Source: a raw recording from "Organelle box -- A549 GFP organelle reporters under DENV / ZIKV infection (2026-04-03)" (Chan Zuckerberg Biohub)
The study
Live A549 human lung adenocarcinoma cells, each well carrying one GFP-tagged organelle marker, are imaged in 3D on a spinning-disk confocal in two uninfected wells, a Dengue-virus well and a Zika-virus well. The collection allows organelles and cell shape to be compared across these conditions.

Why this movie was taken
It is one of nine fields from Zika well D1 with the LAMP1 marker, and was not chosen for what it shows. Left: GFP-tagged LAMP1, a lysosome marker, as a maximum projection that may not span the whole cell depth. Right: label-free phase of the same field, one plane, reconstructed from brightfield. There are four frames, at 0, 6, 12 and 18 h after the first; filming began a few hours after virus was added, at an unstated dose. Scale 0.352 µm per pixel. Fluorescence is shown with gamma 0.7 and fixed contrast, and the brightest parts can saturate; bleaching, drift and focus are not corrected. No channel reports which cells are infected, and cells can move, divide or detach unseen between frames. Fields of one well may overlap and are not independent replicates.

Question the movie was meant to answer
In a well given Zika virus, do the LAMP1-GFP signal and the cells' appearance change over 18 h, and if so, how and in which cells?

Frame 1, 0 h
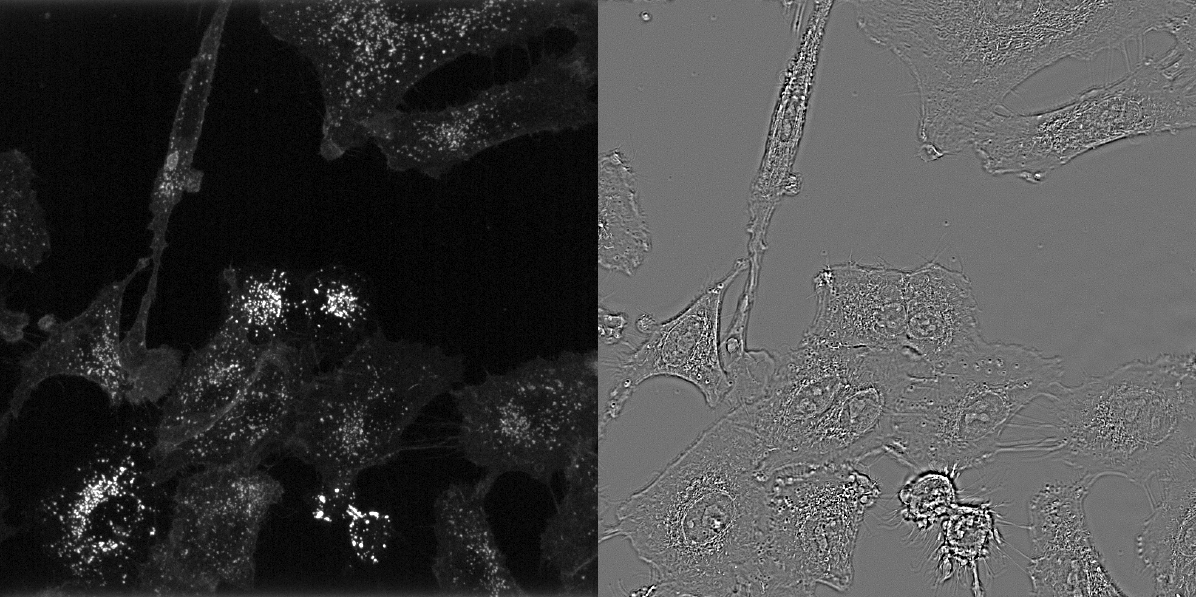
These A549 cells carry GFP on LAMP1, a heavily glycosylated protein of the late endosome and lysosome membrane. New LAMP1 leaves the Golgi and reaches lysosomes directly or by way of the plasma membrane. Lysosomes digest endocytic and autophagic cargo, and motors carry them along microtubules between the cell edge and the perinuclear region. From other work, Zika enters by endocytosis, fuses in acidified endosomes and replicates on ER membranes, so the experiment asks whether infection later alters lysosome abundance, position or cell health.

A few hours after virus addition, most cells are spread and adherent, with intact nuclei and many small LAMP1 puncta, often denser near the nucleus. In these cells a faint haze also outlines the cell body and edges, probably surface and other non-lysosomal LAMP1. Three spread cells differ: two neighbours at the top of the central cluster hold tight, bright clumps, and one at lower left has bright puncta around its nucleus, with little haze. Uneven reporter expression or lysosome load could explain this; infection cannot be assigned. Two touching round cells with retraction fibres and coarse, bright LAMP1 clumps may be newly divided daughters or stressed, detaching cells.

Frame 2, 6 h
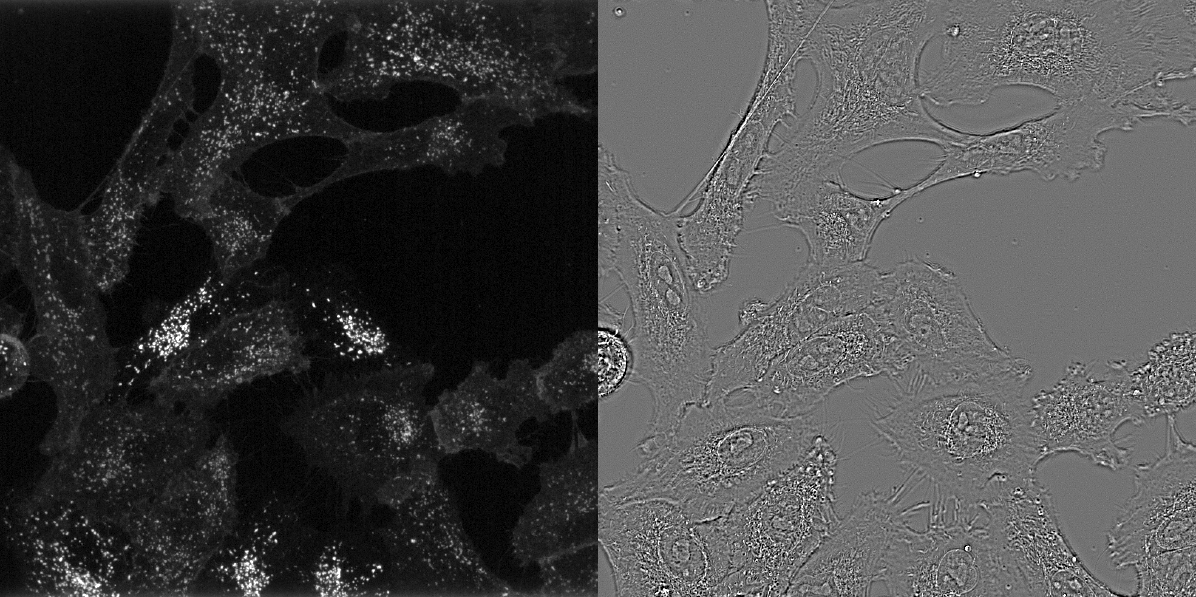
The A549 cells have stayed motile and adherent rather than collapsing. Cells along the top have spread into open space, joined by bridges around gaps, and most nuclei look intact. Identities are uncertain after 6 h, but five LAMP1-bright cells are again present. The two neighbours in the central cluster, probably the same ones, have moved apart around a dimmer cell, their lysosome clumps now about 70 µm apart instead of 26; the clumps have stretched, one with puncta trailing along its length, as expected of transport along microtubules.

The touching round pair is gone, and two flat cells with bright puncta lie nearby at the bottom. These are probably the same two respread, favouring newly divided daughters over dying cells. Brightness thus looks like a persistent, perhaps inherited, difference in reporter expression or lysosome load, with no clear spread to neighbours.

Two compact, granular cells now touch at the right, where one broad, flat cell lay at 0 h. They may be its daughters still respreading, though one could have come in from outside the view. A new round cell at the left edge, with strong LAMP1 haze around its rim, may be dividing or detaching. Neither sign identifies infection: touching granular pairs like this also occur in an uninfected well.

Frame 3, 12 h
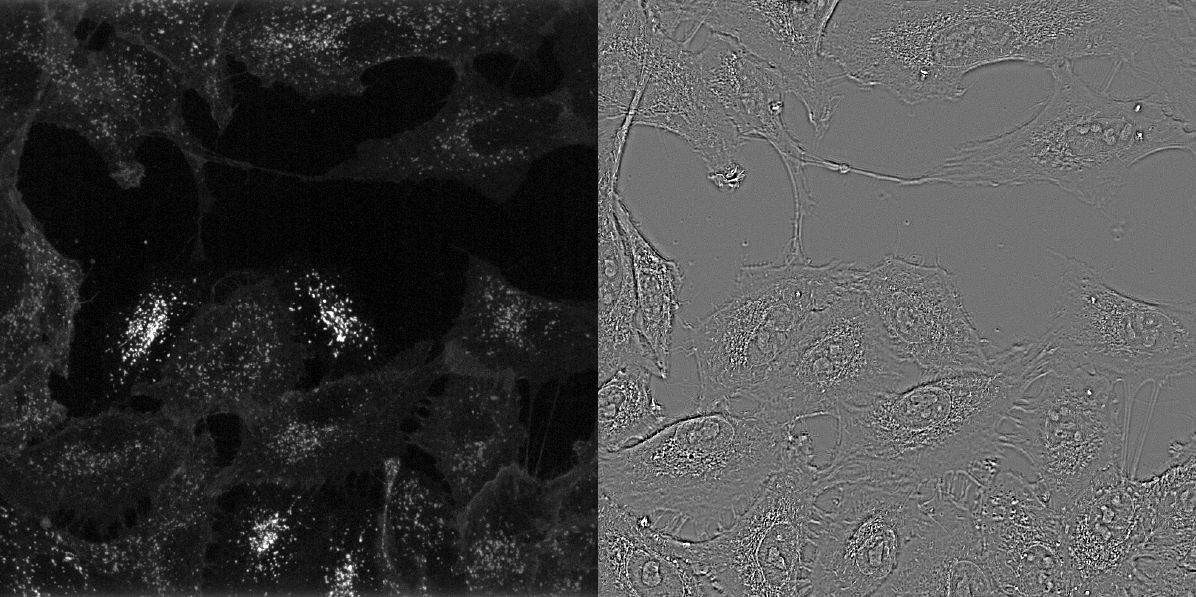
The A549 cells are still migrating and remodelling their contacts. Upper cells have pulled back from the central cluster, raising the open area from about 12% to 17% of the field. Long, thin tethers, one leading toward a spread cell and another toward the cluster, probably mark cell bodies retracting faster than their last adhesions release. A crumpled lobe on a withdrawing upper-left edge fits membrane folding as the edge retracts, or actin-driven ruffling.

The LAMP1-bright pair still flanks the dim cell, and two bright cells remain at the bottom. The pair are flat, with little surface haze, so their GFP lies mainly in lysosomes. These have rearranged around the cell centre without an obvious shift in position. That persistence over 12 h favours a lasting cell-to-cell difference over a brief stress response; an uninfected well also holds such cells, so the virus is not needed for it. Many other cells' puncta are dimmer, but puncta dim in uninfected wells too, so bleaching, focus or growth of the culture is likelier than Zika.

At the right, two flat, spread cells with clear nuclei lie close to where the compact, granular pair was: probably that pair respread, which fits recent division better than death. The round left-edge cell is gone, and compact, sharp-edged cells lie near its place; division is possible but unproven. There is no widespread rounding or vacuolation, which does not rule out infection.

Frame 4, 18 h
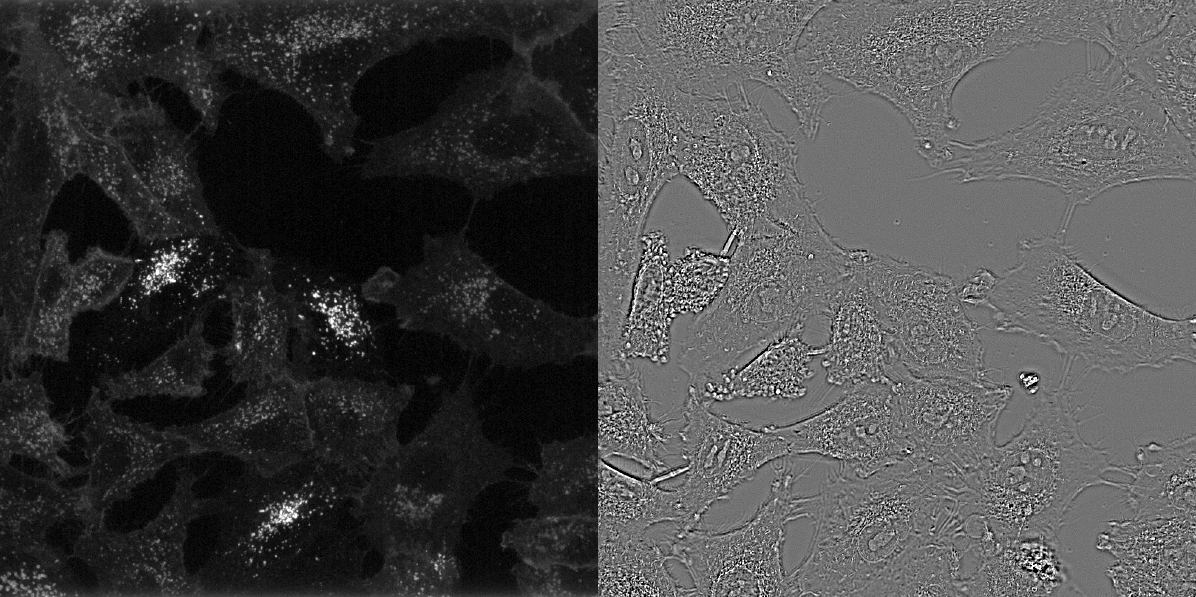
The A549 cells have closed part of the gap, and open area falls from about 17% to 11% of the field. Both sides contributed: upper-left cells advanced, while the left LAMP1-bright cell moved to meet them, its lysosome clump shifting about 20 µm to the side of the nucleus facing them. The long tethers are gone, released or reabsorbed.

Several small, granular, sharp-edged cells now appear, two touching beside that bright cell and two, joined by a thin strand, where the dim middle cell lay. These are probably daughters still respreading, including daughters of the dim cell, though similar strands link other cells and migration or shrinkage also fits. Their stronger surface haze probably reflects thicker cell bodies. Touching pairs of this kind also form in an uninfected well, so they are not a mark of infection.

The bright pair persists, with many lysosomes still clustered near the nucleus and some dispersed outward in the left cell, as two-way microtubule transport would produce; one bright bottom cell also remains. A small refractile body and a coarse, vesicle-filled mass at lower right suggest isolated cell death or debris, again seen in uninfected wells.

Over 18 h, this field shows lasting cell-to-cell LAMP1 differences and local shape changes, but no shared lysosomal response beyond a dimming of puncta that uninfected fields match. Nothing here can be attributed to Zika.

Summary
LAMP1-GFP marks late endosomes and lysosomes, which digest endocytic and autophagic cargo and move along microtubules between the cell edge and the nucleus. Some LAMP1 also passes through the surface membrane. At 0 h, most cells showed modest puncta over a faint surface haze, while five had much brighter lysosomes: two neighbours in the central cluster, one lower-left cell and a touching round pair. By 6 h the round pair had gone and two flat bright cells lay nearby, so the pair probably respread after division; at the right, two granular cells touched where one broad cell had been. Upper cells had spread and joined by bridges. By 12 h they had retracted, leaving long tethers, and two flat cells lay where the granular pair had been. By 18 h upper-left cells and the left bright cell had moved together, closing part of the gap, and new granular couples had appeared. The central bright pair, probably the same cells throughout, kept lysosomes clustered near their nuclei while the organelles rearranged. There were isolated signs of death or debris, but most cells stayed spread and adherent.

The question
The movie answers this partly. Signal and appearance did change, but mostly in individual cells. The bright pair kept its strong, clustered LAMP1 signal in all four frames, and no brightening spread to neighbours. In the other cells the brightest puncta lost about 40% of their signal by 18 h while surface haze held steady; three uninfected fields lost 32–40%, so bleaching, focus or growth of the culture explains this better than Zika. Persistent bright, low-haze cells, touching granular pairs and refractile debris also occur in uninfected fields. No general rounding, vacuolation or lysosome relocation appeared. Nothing here is therefore specific to Zika, but infected cells are unmarked and few fields were compared, so an effect in some cells is not excluded. Timing matters too: in A549 cells given a low dose, infection peaked at about 48 h and marked cell death with one strain came after that (PMC6630673), later than this movie probably reaches.

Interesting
1. The bright cells have intense lysosomes but only about a third to a half of the surface haze of other cells. Simple overexpression would be expected to raise both, so they may route LAMP1 differently, degrade less or hold autofluorescent material. An uninfected field holds three such cells for 18 h, so the state does not need virus. The pattern is clear; the cause is a guess. Test with surface and total LAMP1 antibodies, a lysosomal activity probe and cells without GFP.

2. The bright state may pass to daughters: the bright round pair at 0 h probably became the two flat bright cells at 6 h. Confidence is moderate, because the six-hour gap hides the link. Test by filming every 5–10 minutes with a DNA label and following lysosome signal through division.

3. Small, granular couples may mark recent division rather than disease. At the right, one broad cell (0 h), two touching granular cells (6 h) and two flat cells (12 h) follow in nearly the same place; at 18 h another couple lies where the dim middle cell was. A similar pair occurs in an uninfected field. Incoming cells or stress remain possible. Test with faster filming, a caspase reporter and viral-antigen staining of the same cells, alongside uninfected wells.

